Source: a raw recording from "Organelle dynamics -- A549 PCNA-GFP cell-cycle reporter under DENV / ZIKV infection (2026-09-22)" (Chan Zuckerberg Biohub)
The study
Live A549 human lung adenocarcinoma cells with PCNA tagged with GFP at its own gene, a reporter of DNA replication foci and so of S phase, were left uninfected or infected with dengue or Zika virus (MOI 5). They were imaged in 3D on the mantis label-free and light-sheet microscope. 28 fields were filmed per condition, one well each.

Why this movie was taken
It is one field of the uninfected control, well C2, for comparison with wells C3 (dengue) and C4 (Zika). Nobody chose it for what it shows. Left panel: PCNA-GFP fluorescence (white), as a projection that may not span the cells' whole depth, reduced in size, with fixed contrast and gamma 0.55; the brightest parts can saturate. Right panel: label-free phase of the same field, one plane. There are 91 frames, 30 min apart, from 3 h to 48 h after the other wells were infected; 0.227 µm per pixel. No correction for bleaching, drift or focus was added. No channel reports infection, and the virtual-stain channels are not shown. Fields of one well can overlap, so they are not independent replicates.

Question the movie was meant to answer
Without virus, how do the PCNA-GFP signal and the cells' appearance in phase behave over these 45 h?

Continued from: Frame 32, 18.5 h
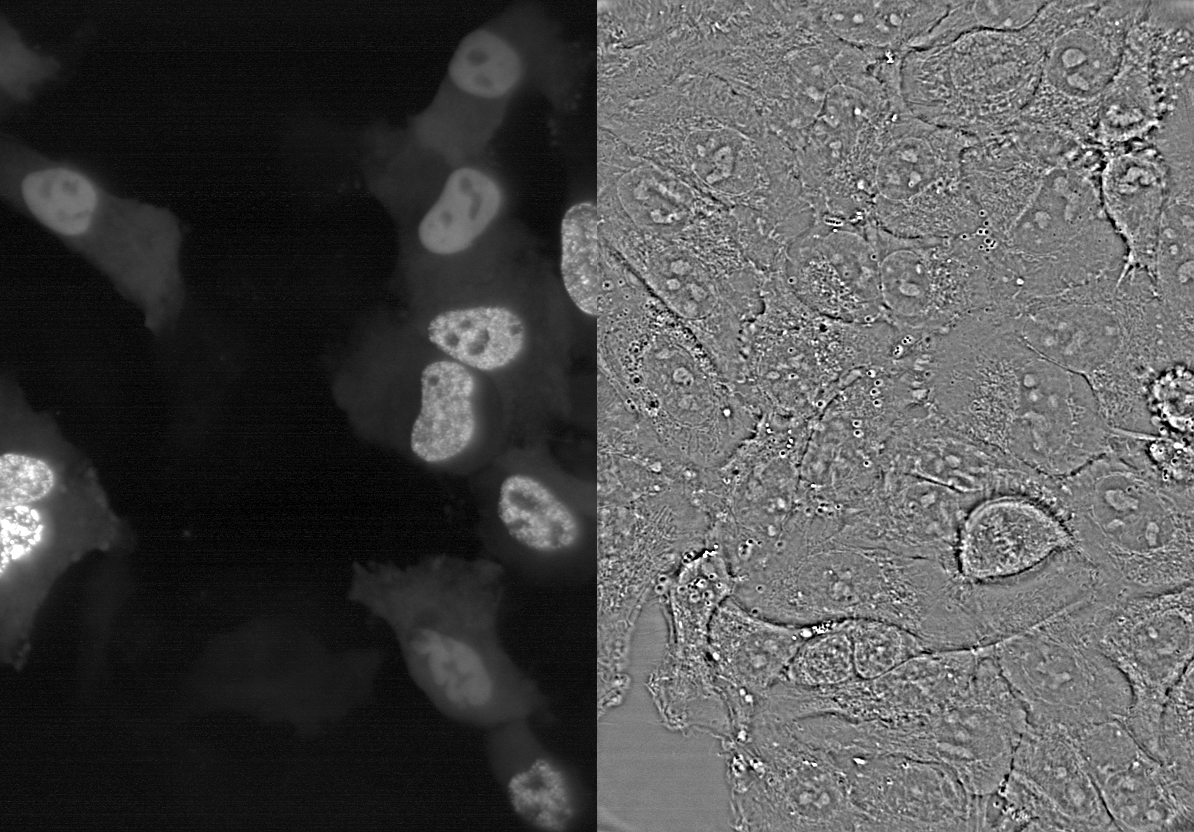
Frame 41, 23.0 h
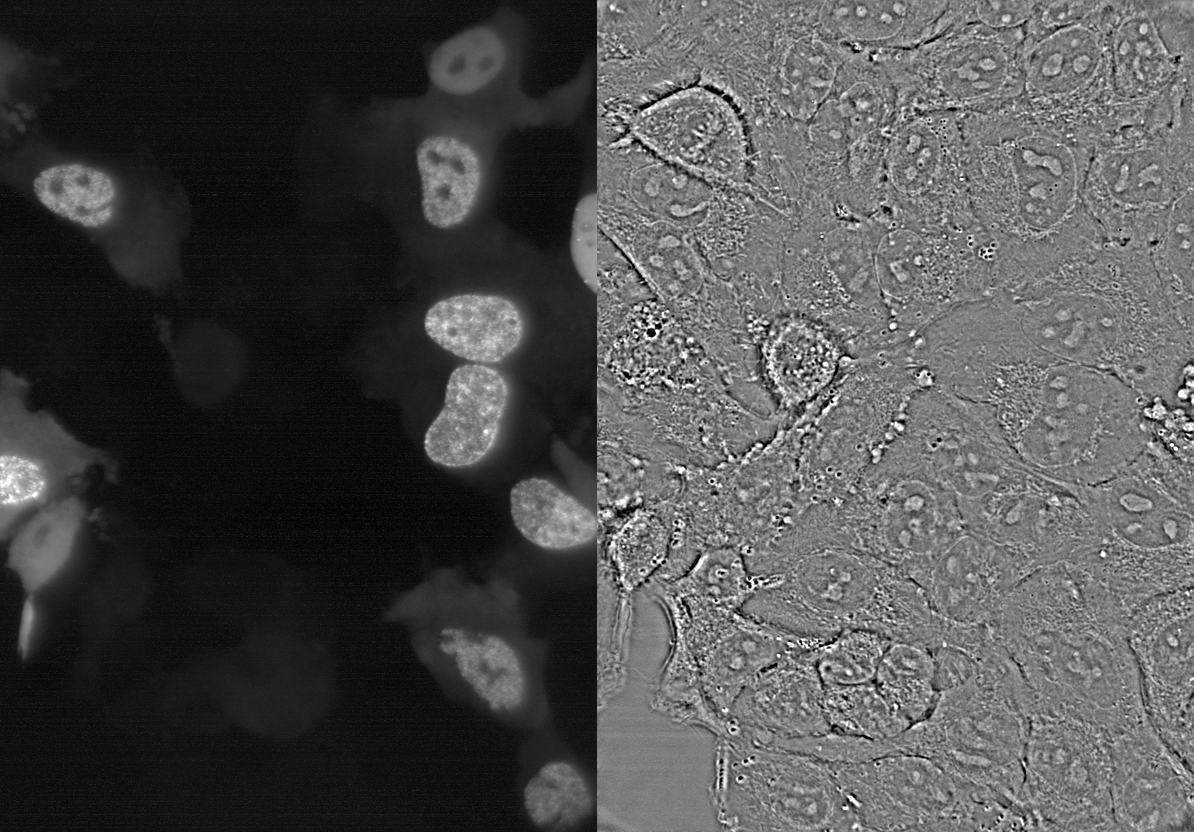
Three more daughter cells cross from G1 into S phase. The upper-left and uppermost central nuclei are smooth at 19.0 h, faintly speckled by 20.0 h and clearly punctate by 21.0 h, and the lower central nucleus has foci by 20.5 h. If identities hold, G1 lasted about 9 h in the upper-left daughter, 12 h in the lower one and 14 h in the uppermost one, almost twice that of its kidney-shaped sister. The middle central nucleus, the oval one just above the kidney-shaped one, enlarges as its strong foci become a finer, even speckle, repeating the early-S change seen in its neighbour.

The right-edge nucleus has large spots at 22.0 h and is smooth by 23.0 h, giving an S phase of roughly 16 h. At the left margin, the lower nucleus loses its very bright clusters by 20.0 h and stays smooth until 22.0 h. At 22.5 h that cell has pulled in, leaving retraction fibres, and PCNA fills it evenly with no nuclear boundary, so it has entered mitosis after about 2.5 h of G2. A smaller, dimmer cell, probably a daughter, lies there at 23.0 h.

GFP-poor cells continue to round up, one of them dividing at 20.5 h, and the right-margin clump remains fragmented, so its death stays possible.

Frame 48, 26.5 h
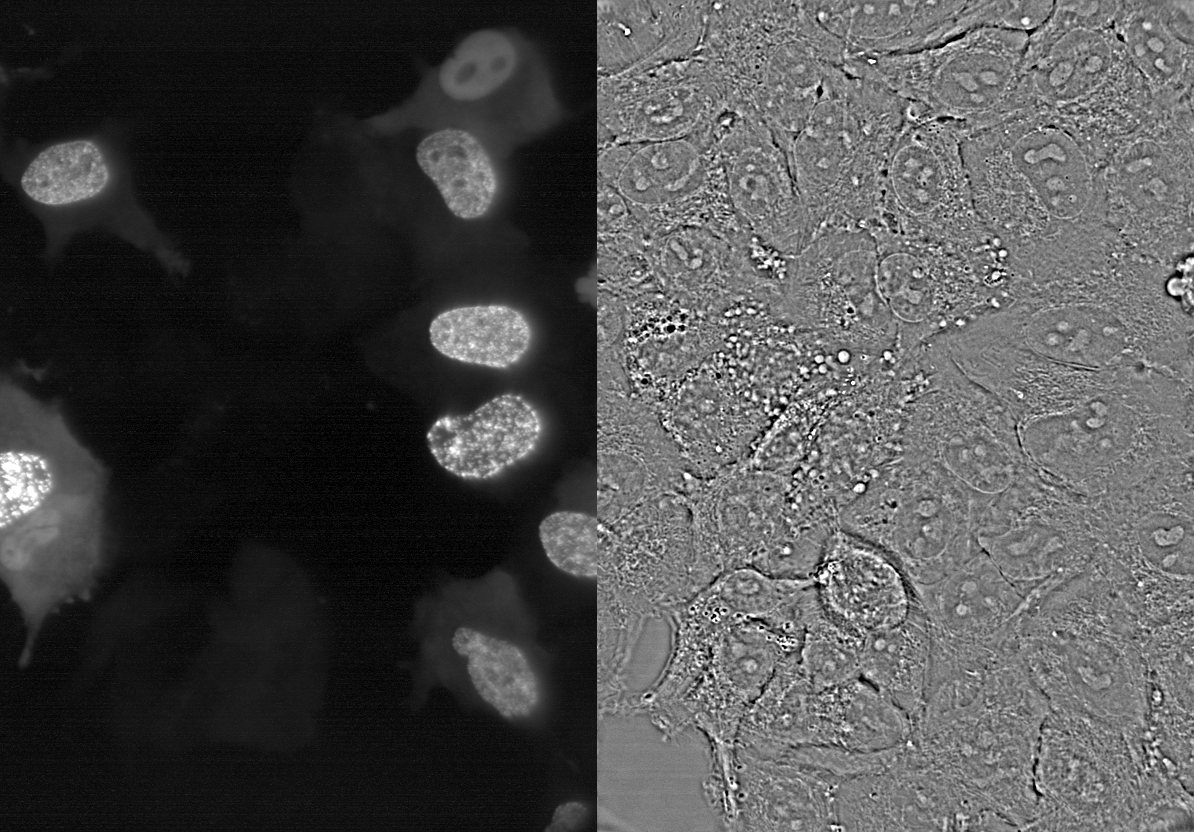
The kidney-shaped nucleus moves into mid S phase, probably as its early replicons finish and PCNA is reloaded onto later-replicating chromatin. Its even speckle persists through 25.0 h, sharpens by 26.0 h, and becomes separate bright foci at 26.5 h, many at the nuclear rim and around a dark nucleolus. It has replicated for about 13 h without reaching a late pattern, so the right-edge cell's 16 h S phase no longer looks unusual here. The oval neighbour keeps its fine speckle. The upper-left nucleus becomes more evenly speckled, following the same early-S course, while the topmost cell remains smooth, in prolonged G1 or quiescence.

The right-edge nucleus, still smooth, slides across the image border and is gone by 25.5 h. By 26.5 h a blebbing cell with diffuse PCNA shows at the border just below where it left, consistent with mitosis after some 3 h of G2, although the division itself is hidden. A separate round body farther down the margin, at the site of the granular clump from 24.0 h, has hardly any PCNA-GFP and appears as two by 25.5 h, so it is probably a GFP-poor cell dividing.

A central GFP-poor cell rounds at 23.5 h, forms two blebbing daughters at 24.0 h and then flattens. Its faint PCNA signal also splits in two.

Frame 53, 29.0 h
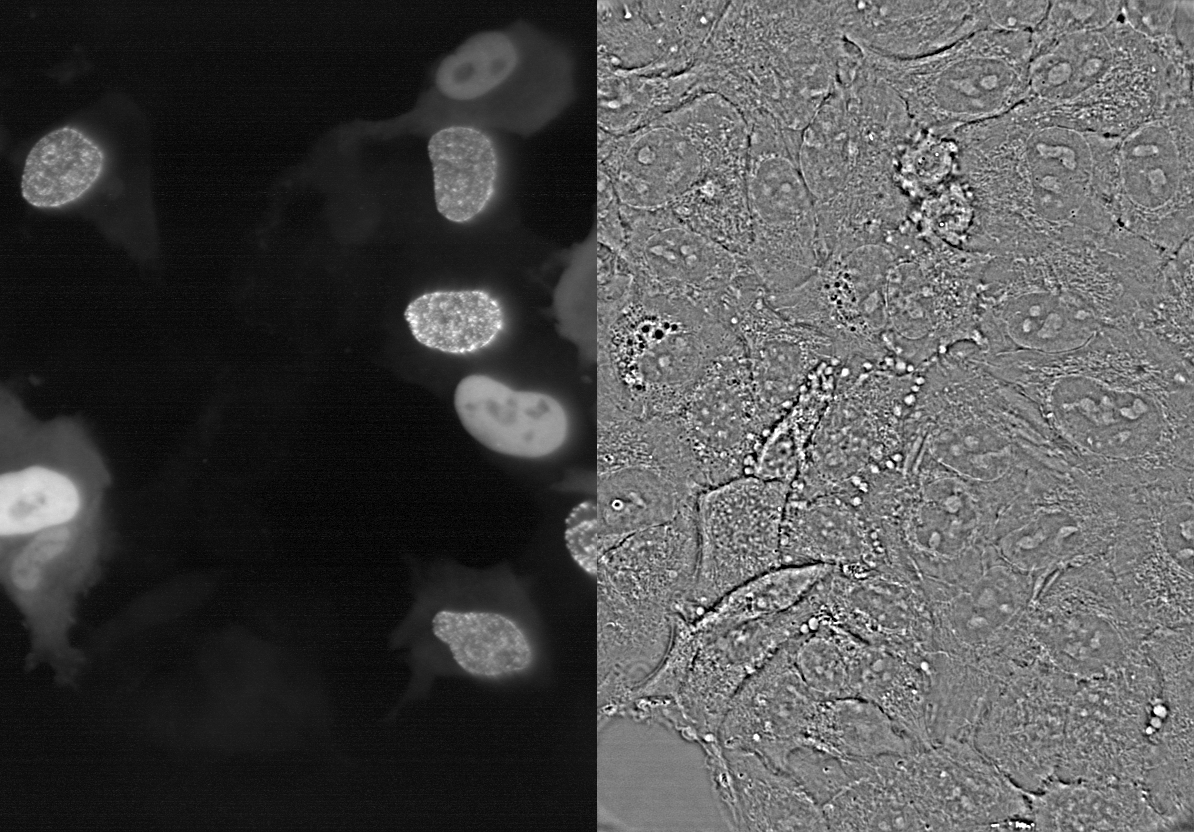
Two cells finish replicating their DNA, and the kidney-shaped nucleus shows how fast the last stages run. Its many foci become fewer, larger spots by 27.5 h, then vanish by 28.0 h, leaving bright, even PCNA around dark nucleoli. If it is one cell throughout, S phase took about 14.5 h, with roughly 12 h in the fine pattern and only about 2 h from separate mid-S foci to none. Probably the last heterochromatic replicons finish nearly together and PCNA is unloaded. The bright left-margin nucleus loses its foci in the same half hour. Both should be in G2; neither has rounded.

The oval neighbour follows about 3.5 h behind, its foci sharpening and gathering at the rim by 28.5 h; the lower right-edge nucleus also has separate rim foci. The topmost cell stays smooth.

Two more GFP-poor cells divide, one by 27.0 h and another by 28.5 h. At the right margin, the blebbing cell with diffuse PCNA spreads from 27.0 h and its phase-bright blebs are gone by 27.5 h, as expected of a cell leaving mitosis. It is not the earlier granular clump, which lay farther down and is no longer visible, so that cell's fate is unknown.

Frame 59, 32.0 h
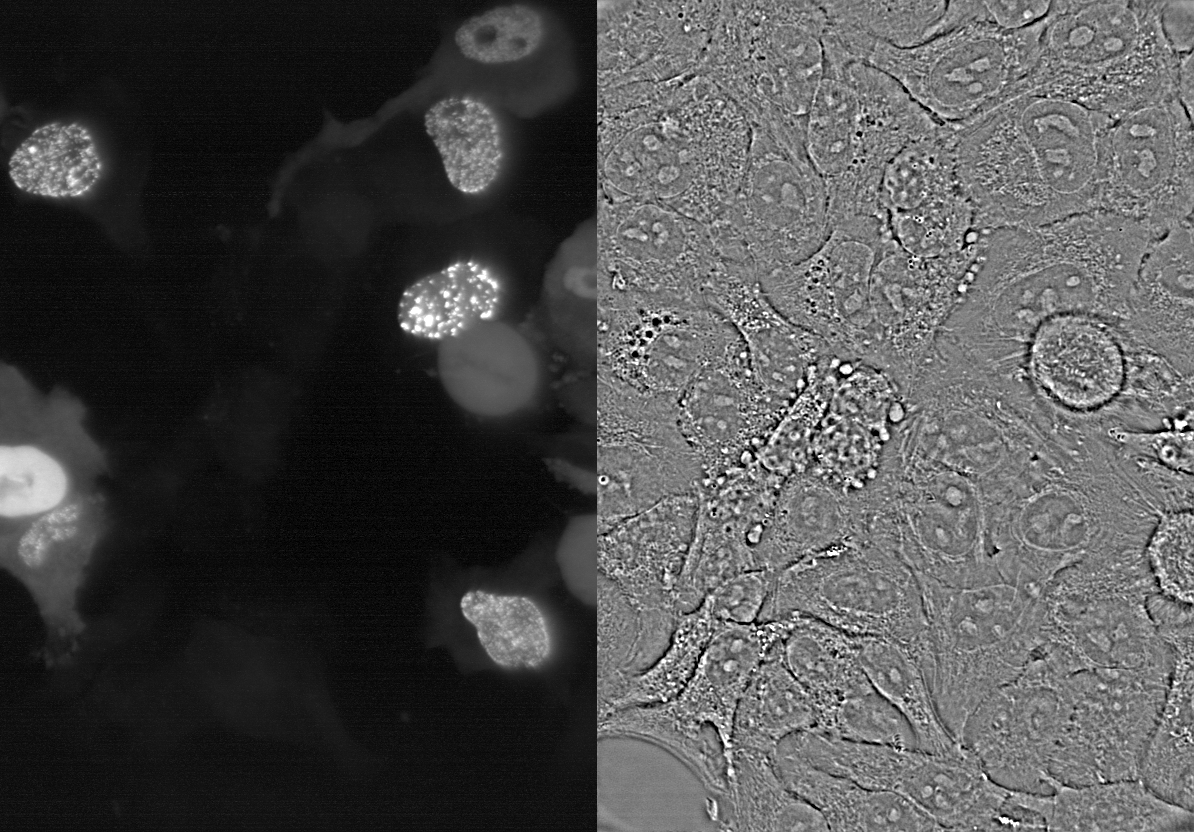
Two cells that left S phase about 2 h apart enter mitosis in the same half hour. The kidney-shaped nucleus stays smooth from 28.0 h, then by 32.0 h the cell is a sphere filled with dim, even PCNA, crossed by a faint darker band that may be aligned chromosomes. The lower right-edge nucleus loses its last large spots by 30.0 h and is also round at 32.0 h. Their G2 phases lasted about 3.5 to 4 h and 2 h, so the delay before CDK1 activation is not fixed.

The oval nucleus reaches late S, its foci merging into fewer, larger clusters; the upper-left nucleus moves into mid S.

The topmost nucleus, smooth at 29.0 h, gains foci abruptly at 29.5 h, so it was in long G1 (roughly 20 h if born between 9.0 and 9.5 h), not permanently arrested. The small left-margin cell begins replicating at 31.0 h, about 8 h after its apparent birth, while its bright neighbour remains smooth.

Two central GFP-poor cells round and divide, by about 30.0 h and 31.0 h, then flatten.

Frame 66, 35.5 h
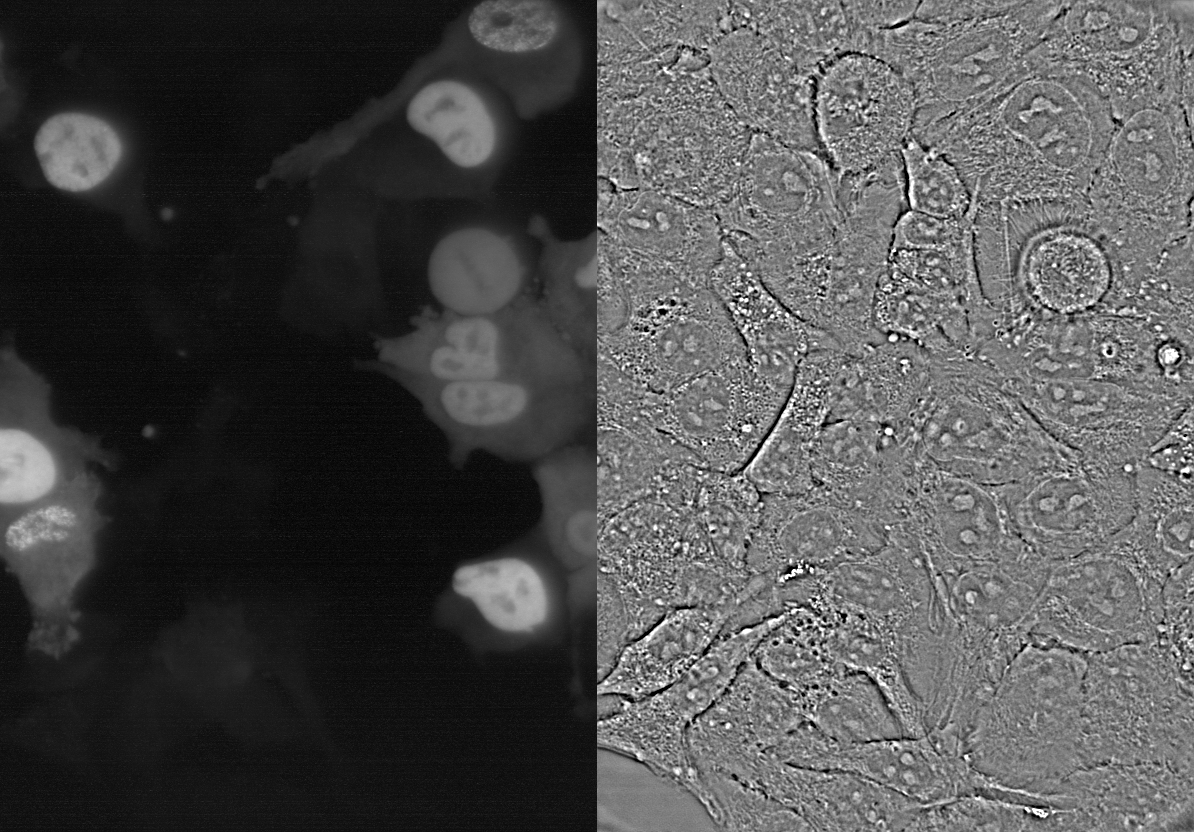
Four nuclei finish replicating DNA within about three hours. The oval nucleus releases nearly all its clusters by 32.5 h, the upper-left nucleus by 33.0 h, the uppermost central by 34.0 h and the lower one by 35.5 h. The lower nucleus shows the order: at 35.0 h a few large spots sit in an already diffuse PCNA pool, so most clamps are probably unloaded before the last heterochromatic replicons finish. Their S phases lasted roughly 13 to 17 h, longest in the oval cell, still a tighter range than their G1s.

The oval cell is in mitosis by 35.5 h after about 3 h of G2, its dark midline band probably a metaphase plate that excludes PCNA. The bright left-margin nucleus has stayed smooth for 7.5 h, the longest apparent G2 yet.

The kidney-shaped cell exits mitosis by 32.5 h. Two nuclei re-import PCNA from 33.0 h but stay close without a clear boundary; overlapping daughters or failed cytokinesis would fit. One of them is already cleft into two lobes as it re-forms, perhaps because its chromosomes did not gather into one compact mass. The right-edge cell also respreads. A GFP-poor cell forms two daughters by 34.0 h.

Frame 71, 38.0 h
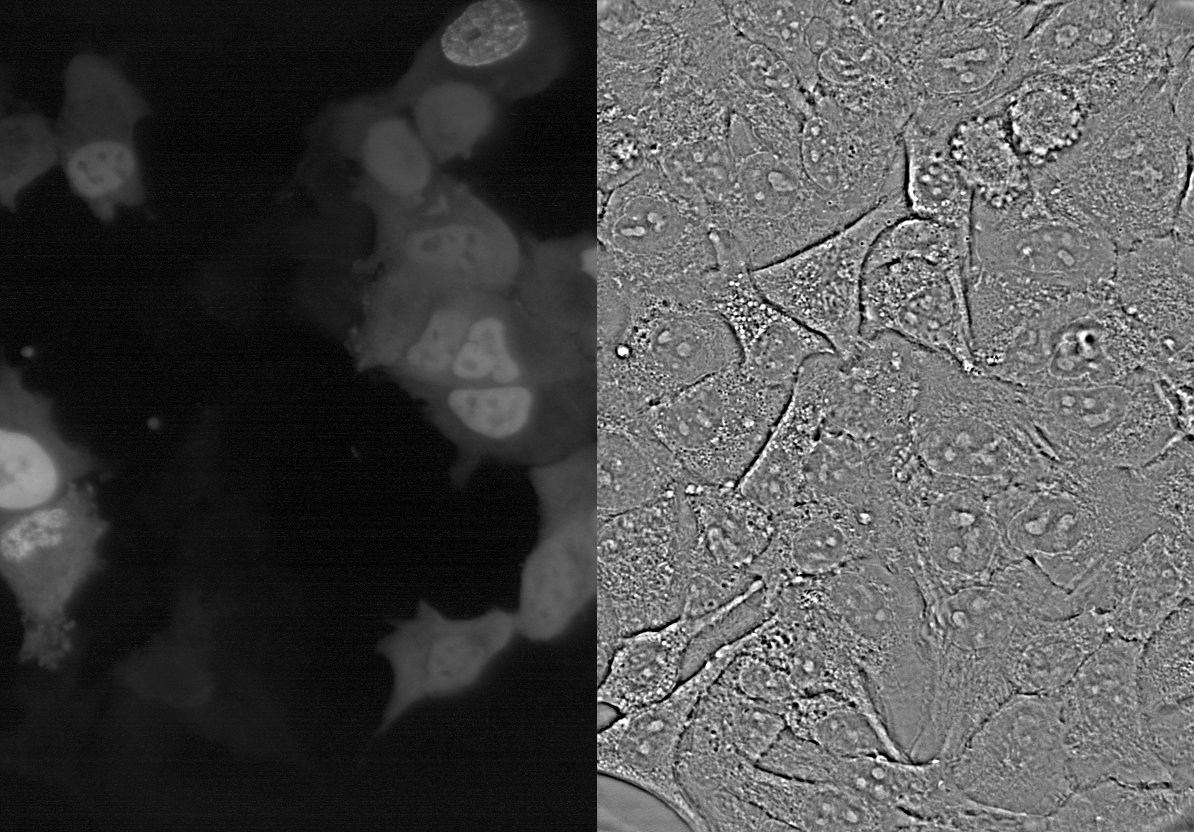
All four cells that left S phase together have now divided, but not in the order they finished replicating. The oval cell splits by 36.0 h and the upper-left cell, smooth at 35.5 h, is elongated and blebbing at 36.0 h, so envelope breakdown to late mitosis took at most about half an hour. The lower cell kept its last foci at 35.0 h, yet its nucleoli fade by 36.0 h, PCNA fills it at 36.5 h and two daughters appear by 37.0 h. It overtakes the uppermost central cell, which is dispersed at 37.5 h and two rounded daughters at 38.0 h. G2 therefore ran from about 1 h to over 3 h, probably set by each cell's CDK1 activation.

If identities hold, three of these are complete cycles of roughly 25 to 32 h. The oval cell was already in G1 at 3.0 h, so its cycle took more than 33 h. Older daughters re-import PCNA without foci.

The small left-margin cell has coarse clusters, probably late S after only about 7 h, while the topmost cell reaches mid S. The bright left-margin nucleus stays smooth at 10 h, suggesting G2 delay, and its PCNA signal has fallen about 40% since 33 h. In other cell types, loss of tagged endogenous PCNA is an early sign of leaving the cycle (PMC5464964).

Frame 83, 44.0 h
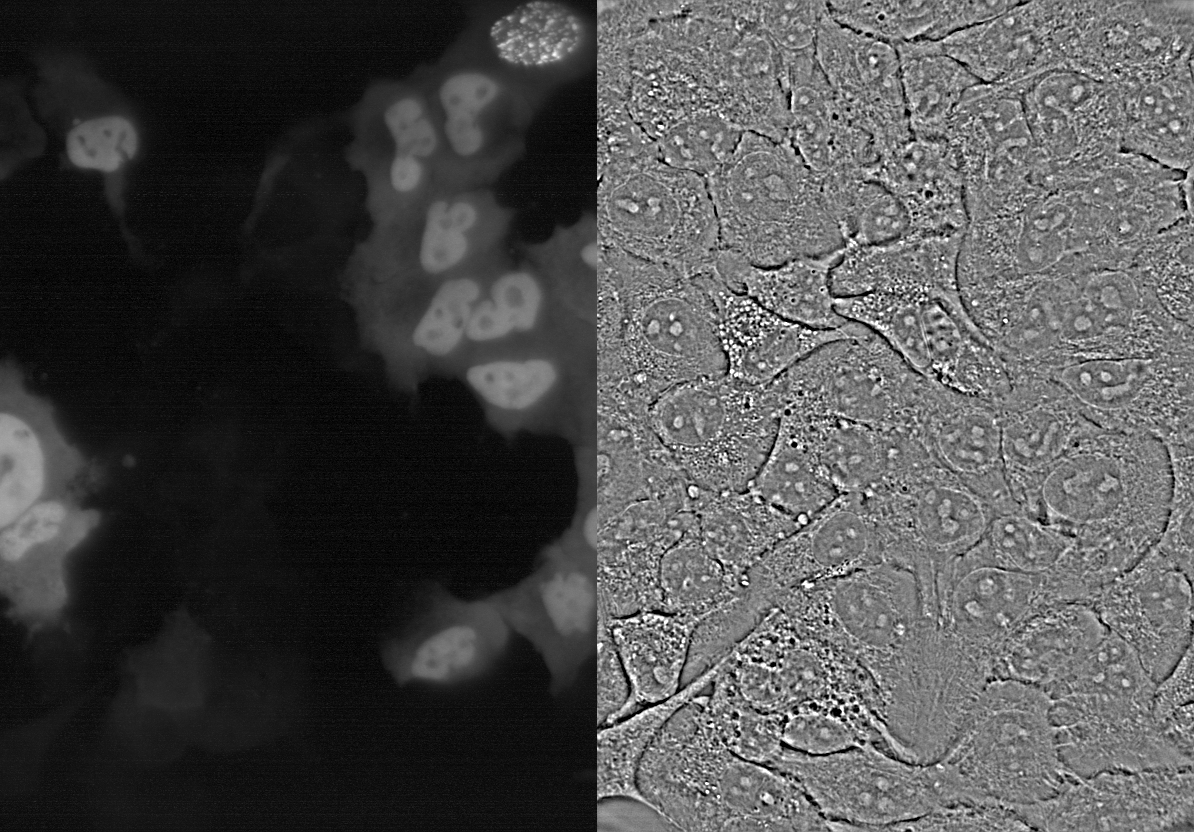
The newborn central daughters spend this interval in G1, rebuilding their nuclei and gradually concentrating PCNA in them. The uppermost pair flattens by 39.0 h with barely visible nuclei, which are clear by 40.0 h and bright by 44.0 h. Import therefore continues for hours after the envelope reseals, perhaps with new PCNA synthesis adding to it. None of these nuclei has foci. Both uppermost daughters are two-lobed from 39.5 h, when their nuclei first show clearly, and in one the lower lobe pinches into a rounded knob by 41.5 h. Because the sisters share this shape from birth, a fault in chromosome segregation is a likely cause, though crowding could add to it. Other central nuclei, smoother at first, become lobed later.

The topmost nucleus moves from a fine pattern to separate bright foci, mid to late S after about 14 h. The small left-margin nucleus loses its distinct clusters and now looks like G2. Its bright neighbour has stayed smooth for 16 h without dividing, strengthening the case for arrest.

A GFP-poor pair rounded at 39.0 h spreads by 40.0 h, probably after division, and two more GFP-poor cells are round at 40.5 h. One lower-left cell fills with vacuoles or droplets, so these can appear without virus.

